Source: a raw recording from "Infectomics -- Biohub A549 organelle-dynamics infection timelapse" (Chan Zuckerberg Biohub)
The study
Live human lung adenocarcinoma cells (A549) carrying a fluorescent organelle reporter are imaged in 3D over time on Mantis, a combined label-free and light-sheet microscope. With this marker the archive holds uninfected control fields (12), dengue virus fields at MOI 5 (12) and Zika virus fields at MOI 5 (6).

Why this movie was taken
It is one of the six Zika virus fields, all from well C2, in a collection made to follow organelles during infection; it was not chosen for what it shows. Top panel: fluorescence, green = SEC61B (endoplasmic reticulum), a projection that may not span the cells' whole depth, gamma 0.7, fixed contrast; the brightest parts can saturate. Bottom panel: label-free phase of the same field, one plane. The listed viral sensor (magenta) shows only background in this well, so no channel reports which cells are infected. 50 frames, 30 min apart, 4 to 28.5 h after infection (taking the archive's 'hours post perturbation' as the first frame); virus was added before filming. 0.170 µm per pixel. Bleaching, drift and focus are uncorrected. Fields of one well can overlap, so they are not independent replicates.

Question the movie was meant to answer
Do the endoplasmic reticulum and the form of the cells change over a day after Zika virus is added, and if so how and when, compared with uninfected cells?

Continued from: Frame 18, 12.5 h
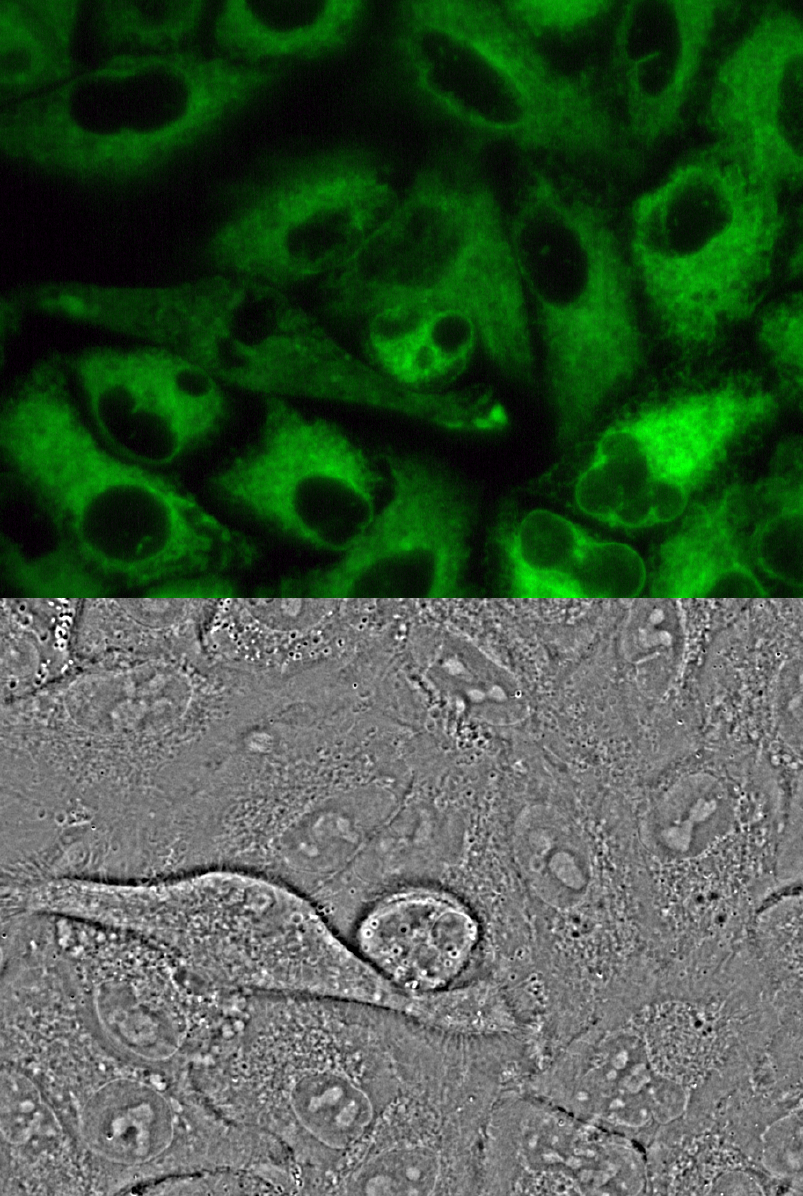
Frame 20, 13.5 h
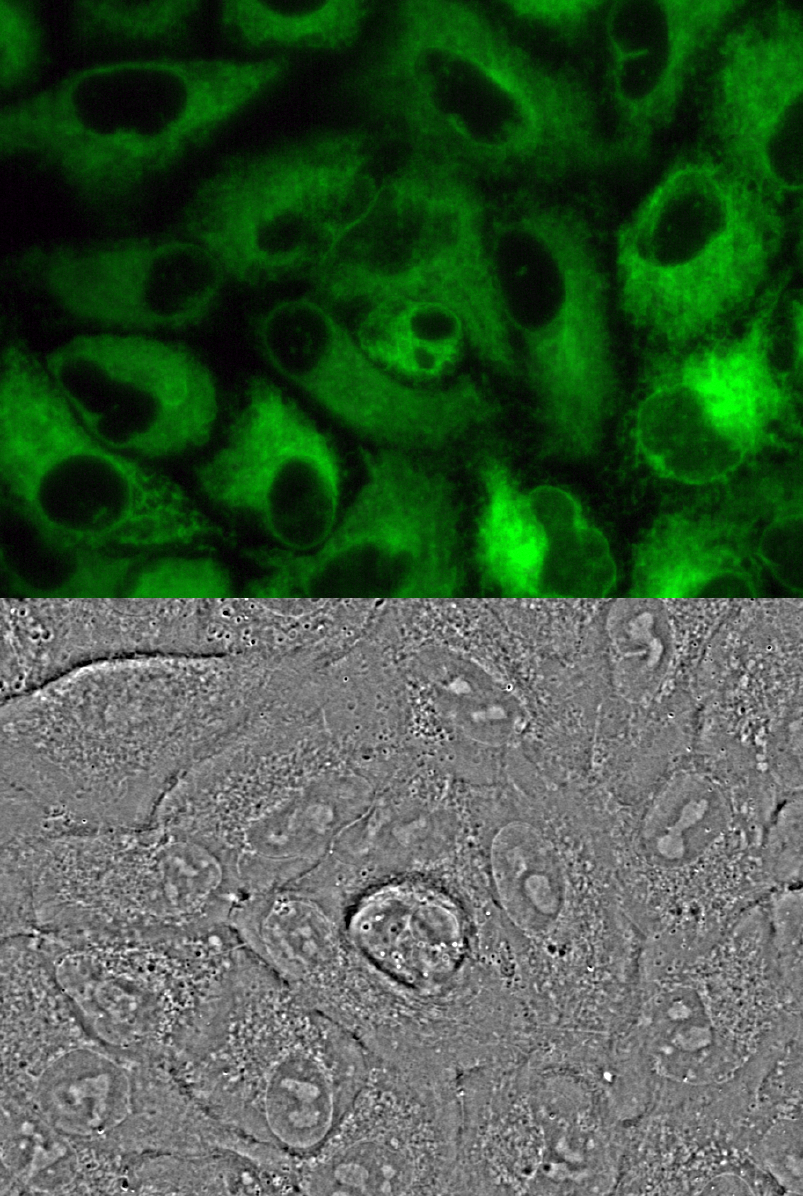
The elongated central cell has divided, so its contraction at 12.5 h was mitotic, not the stress retraction or early death I left open. By 13 h it has split into two thick, separate bodies, with small ER-free spaces at their facing ends. By 13.5 h both daughters have flattened, and SEC61B rims an open oval nucleus in each, with nucleoli in phase. The irregular gaps at 12.5 h were therefore probably separating chromosome masses that excluded ER. The bright SEC61B tip shrinks and disappears, as expected for ER briefly compressed in a withdrawing extension.

The earlier pair of daughters is still maturing: one nucleus rounds up as its lobes merge, while the other stays lobed. Their dense one-sided ER formed on mitotic exit, so it is poor evidence for Zika replication membranes.

The refractile body keeps its SEC61B but shows fewer cavities, perhaps through rotation. Two divisions show continued cycling at 13.5 h, without revealing whether these cells are infected.

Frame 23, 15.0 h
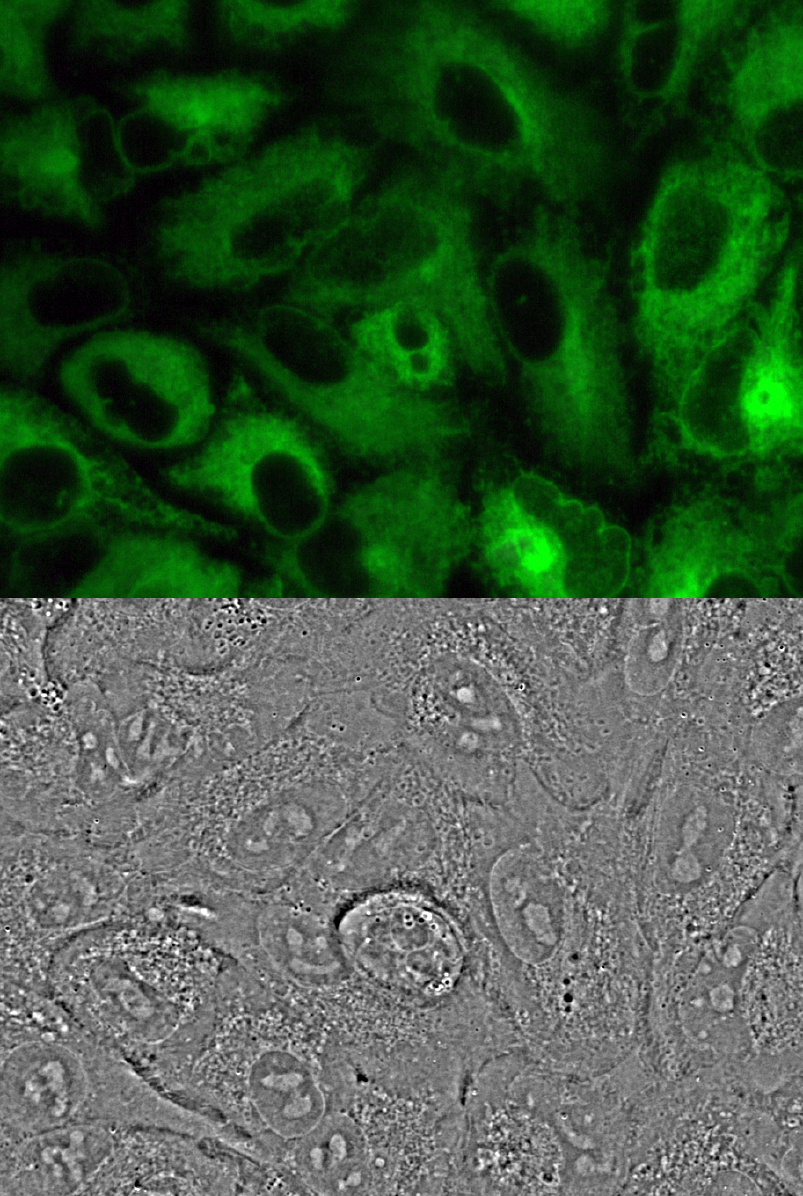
A third cell divides, and this sequence is the clearest so far. Near the field's edge, the broad cell whose SEC61B rimmed one nucleus at 13.5 h has rounded into a refractile ball by 14 h, with ER around and between irregular ER-poor areas, probably chromosomes. By 14.5 h there are two daughters; by 15 h they have flattened, and SEC61B outlines facing nuclei, one with several small compartments, with nucleoli in phase. Dense ER lies on their outer sides, which strengthens the view that lobed nuclei and one-sided ER can follow mitosis here.

The brightest daughters have not lost that asymmetry. Their dense ER becomes more compact beside indented nuclei, and one mass gains a small SEC61B-poor core by 15 h. ER gathering around the centrosome or Golgi could do this; Zika replication membranes are now also a candidate, though unproven. The lobed nucleus bulges and reshapes but stays scalloped, so its lobes are not simply merging.

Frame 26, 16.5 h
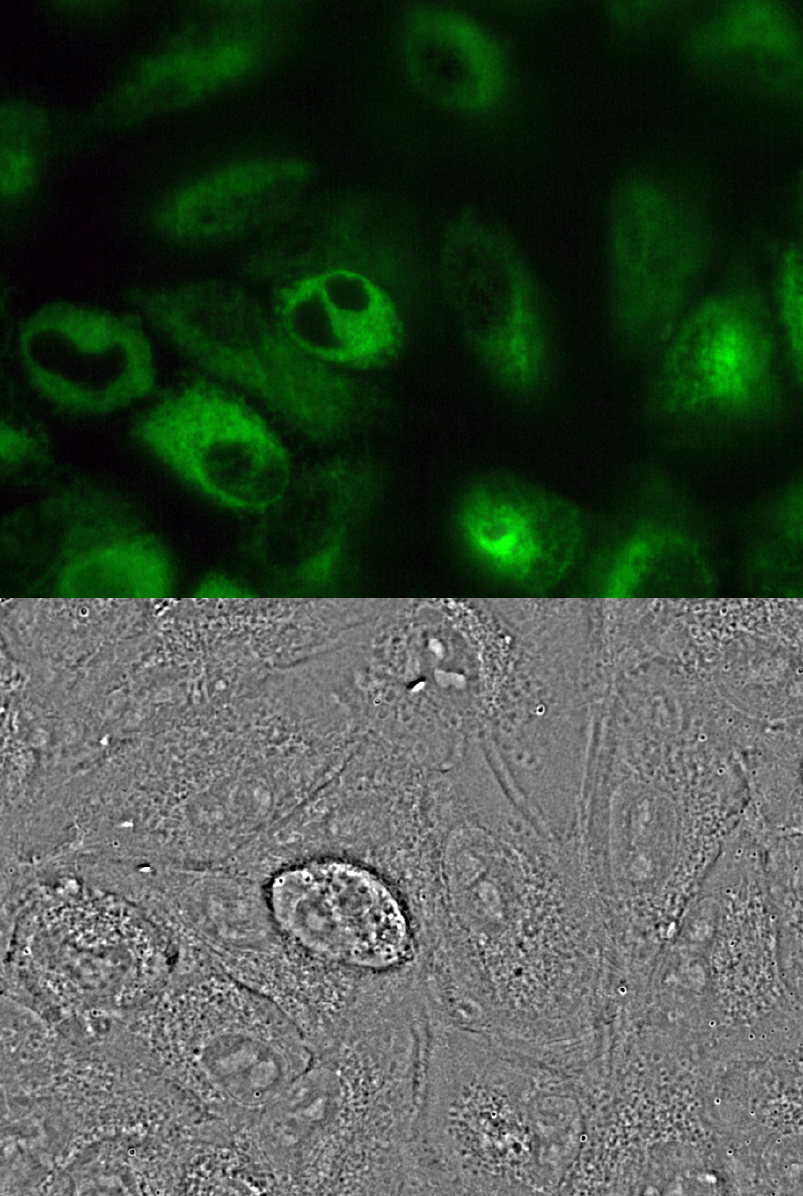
Dense, one-sided ER is now seen in the daughters of two divisions. In the pair that divided at about 14 h, each daughter gathers SEC61B into a compact patch beside its nucleus by 15.5–16 h, as the bright daughters did. In other work, perinuclear ER masses that hold Zika replication sites increase from about 16 h after infection [PMC10754076], but these patches arise at mitotic exit, so centrosome-centred reorganisation fits equally well.

The broad SEC61B dimming by 16.5 h is mostly optical: peripheral lace drops out and texture covers many nuclei, as at 7 h, while phase still shows spread cells. The rising plane reveals more of the refractile body as a SEC61B-filled cell with two large, separate cavities, probably nuclear lobes or vacuoles. This corrects my 8 h suggestion that it was perhaps dying: its ER is organised, and its outline changes from round to tapered, favouring a living cell perched on the monolayer.

The cell that blebbed until 9.5 h, now with a constricted nucleus, stays sharply rimmed and gains a thicker granular margin, suggesting it has contracted again. In the bright daughters, dense ER persists amid clustered granules; its SEC61B-poor cores depend partly on plane.

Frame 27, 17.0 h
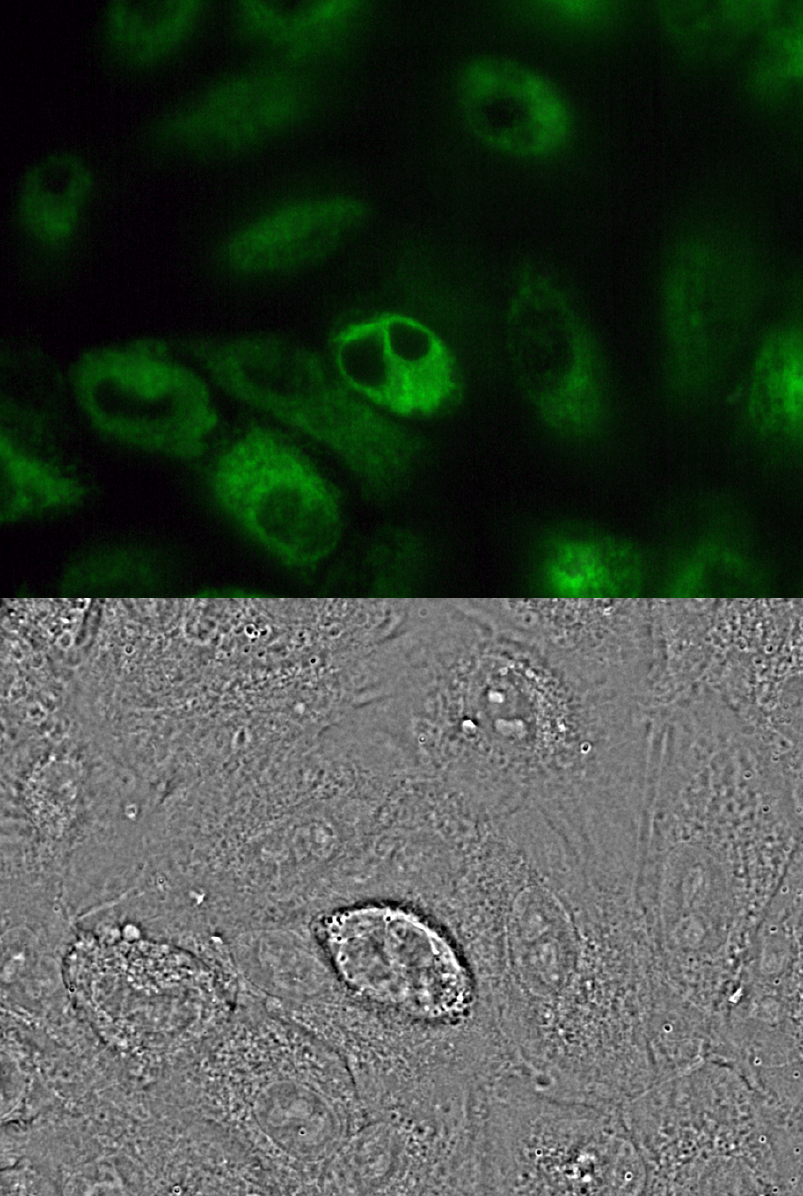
The cells mostly hold their positions and ER organisation over this half hour. Nearly all of them, together with their nuclei and granules, shift about 12–13 µm in the same direction, so this is stage drift rather than a burst of migration.

The perched cell keeps its two ER-free spaces, about 6–7 µm across. They become slightly rounder but stay separated by a thin SEC61B-lined partition, with dense ER to one side. Because this arrangement persists as the margins grow more pointed, the spaces are real compartments and not a fleeting view. They could be nuclear lobes, two nuclei or ER-bounded vacuoles; in other work Zika can induce vacuoles, but one such cell cannot establish infection.

In the formerly blebbing cell with the constricted nucleus, the ER-free space looks narrower and its rim softer, while phase shows small blebs again on a thick, granular margin. Its earlier flattening was therefore not lasting. Renewed rounding or stress is likely, but a focal change probably contributes, since the neighbour's nuclear rim also softens. The bright daughter's dense ER persists near the field's edge, too clipped to judge its core.

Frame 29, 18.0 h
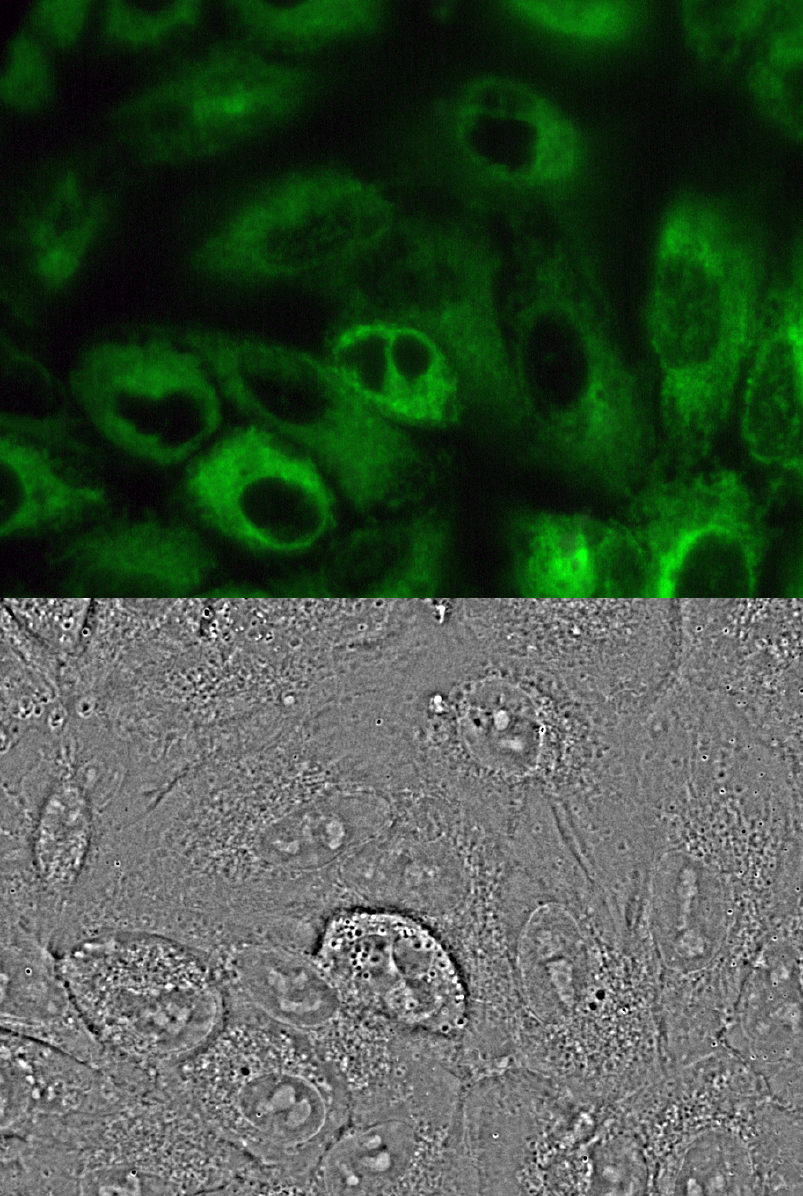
The cells keep an extended, continuous ER. By 17.5 h SEC61B lace is back at many margins and most nuclei are again dark and sharply rimmed, with nucleoli clear in phase. This happens in nearly every cell within half an hour, so it is best explained by the plane dropping back and not by ER regrowth.

In the cell with the constricted nucleus, the ER-free space reopens and stays deeply notched, with nucleoli beside it in phase. The softening I noted at 17 h was therefore mainly focal, though the thick granular margin remains. The perched cell keeps both spaces and their thin partition through the focal change, so they extend in depth; clear vesicle-like bodies also appear in phase, leaving nuclear lobes or vacuoles open.

The two bright daughters retain dense ER, one as a compact mass beside its nucleus, the other as a crescent hugging it. This asymmetry now outlasts mitotic exit by about six hours, but post-mitotic organisation and Zika remodelling remain indistinguishable.

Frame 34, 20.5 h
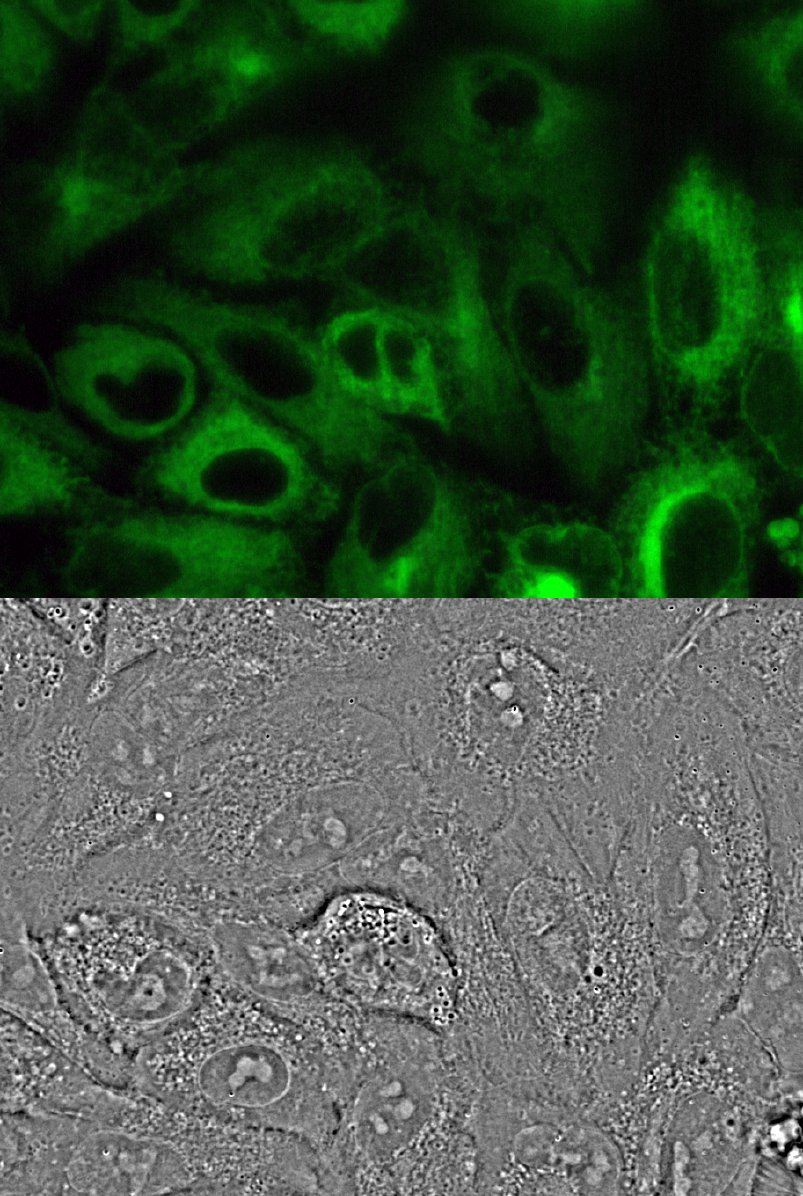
Compact ER accumulations beside nuclei are becoming more widespread. Both daughters of the 14 h division hold a bright SEC61B focus 3–6 µm across from 18.5 to 20.5 h, and by 19.5–21 h a similar one lies by the nucleus in the cell below the perched cell. In the brightest pair, one daughter's mass looks nearly solid from 19 h, though saturation and plane could hide cores, while its sister keeps a crescent against a smooth, oval nucleus. These survive the focal swing that brightens lace everywhere at 18.5–19.5 h, so they are real accumulations. Zika replication membranes, which concentrate ER beside the nucleus at this stage in other cells [PMC10754076], or post-mitotic ER organisation are both possible.

The cell with the once-scalloped nucleus shows ER-textured bands across its nuclear space at 18.5–19 h, with a bright patch in a notch, so its nuclear folding has recurred; the bands clear as the plane changes.

The perched cell's two spaces give way to smaller cavities and return by 20 h, so they are subdivided in depth; this is not fragmentation. A refractile body with rounded, SEC61B-filled lobes enters beside the crescent-bearing daughter by 20.5 h; blebbing in a dying cell is likely, but its origin lies outside the field.

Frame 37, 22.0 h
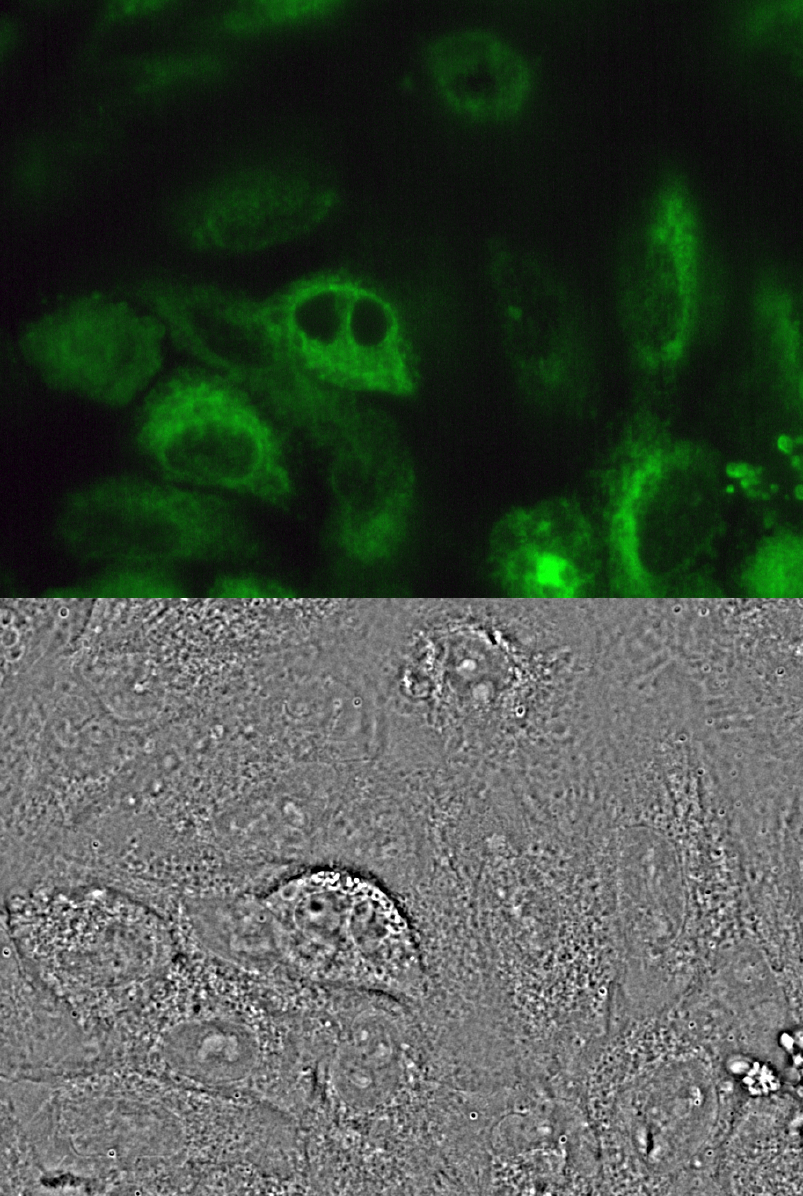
Most cells remain spread, and their apparent loss of ER is chiefly the fluorescence plane rising: peripheral SEC61B lace fades stepwise and texture covers nuclei, including that of the formerly blebbing cell, while phase still shows cytoplasm. The perched cell instead gains clarity, its two spaces rounding to about 7 µm either side of an intact partition, so they lie high in the cell; nuclear lobes or vacuoles remain possible.

The nucleolus-rich cell near the top, the same cell whose nuclear outline was scalloped at 9.5–10 h, probably contracts or becomes stressed. Refractile, bleb-like bodies cluster beside it by 21.5 h and its phase margin roughens by 22 h, although its nucleoli persist. Its narrower SEC61B ring may be partly focal, and attached debris could mimic blebs.

Beside the crescent-bearing daughter, the refractile body now appears as scattered SEC61B-filled beads, favouring fragmentation of a dying cell of unknown cause, though drift also brings more of it into view. Both daughters keep their dense ER as the plane rises, so it extends in depth. Its dimming is no evidence of dispersal, and infection remains unproven.

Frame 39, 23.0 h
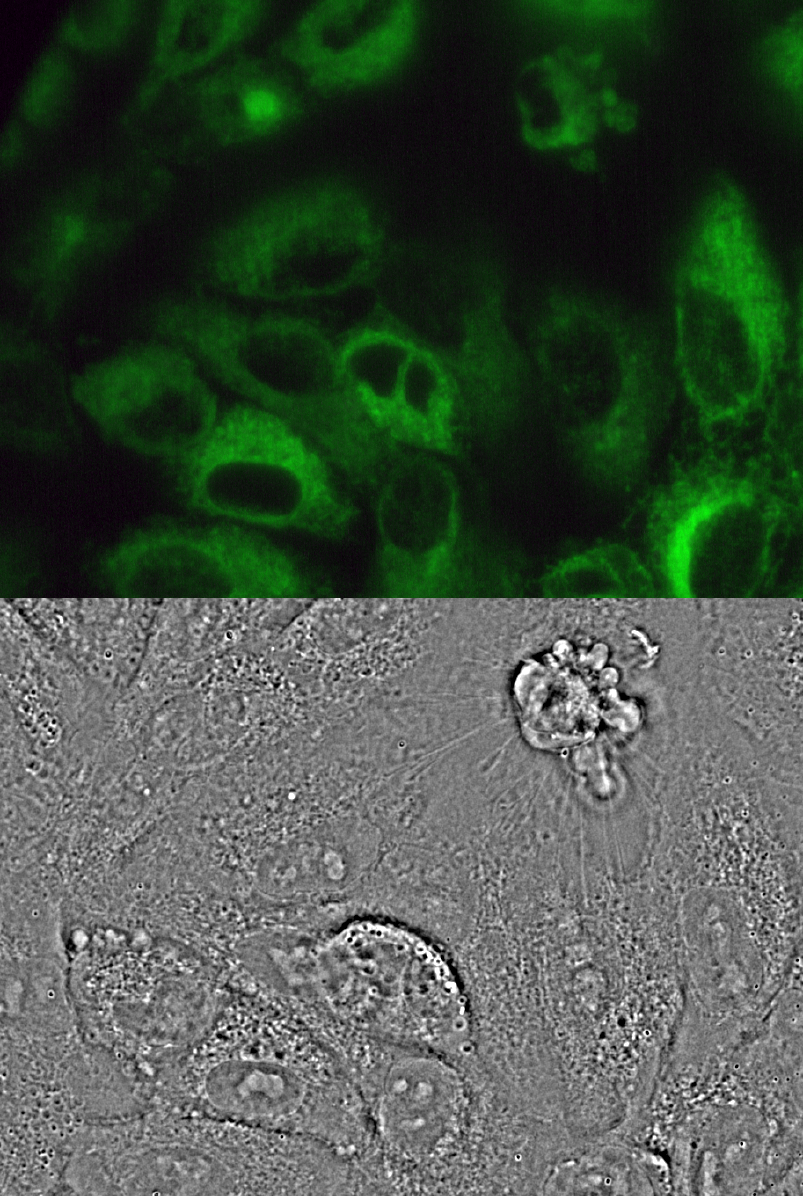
The nucleolus-rich cell near the top has probably begun to die, supporting the stress I suspected at 22 h. At 22.5 h it is still flat, with nucleoli and a SEC61B ring. By 23 h it has contracted into a refractile body with bulging lobes, leaving probable retraction fibres radiating across its former footprint. SEC61B fills many lobes, so ER has been pushed into blebs, and an ER-poor space remains to one side. Actomyosin contraction during apoptosis would fit this collapse within half an hour. Violent mitotic blebbing is less likely given the earlier stress and folded nucleus. Zika can kill cells in other work, but infection, imaging stress or spontaneous death cannot be separated here.

Elsewhere, nuclear rims and lace sharpen together as the plane drops, so ER has not regrown. The bright daughter's crescent persists, while its sister's dense mass is lost to view through drift. In the pair born at 14 h, the upper daughter's compact SEC61B focus, about 5 µm wide, returns to view, so it has lasted through the focal change; the fainter one in its sister lasts too. Centrosome-centred ER and Zika replication membranes both remain possible.

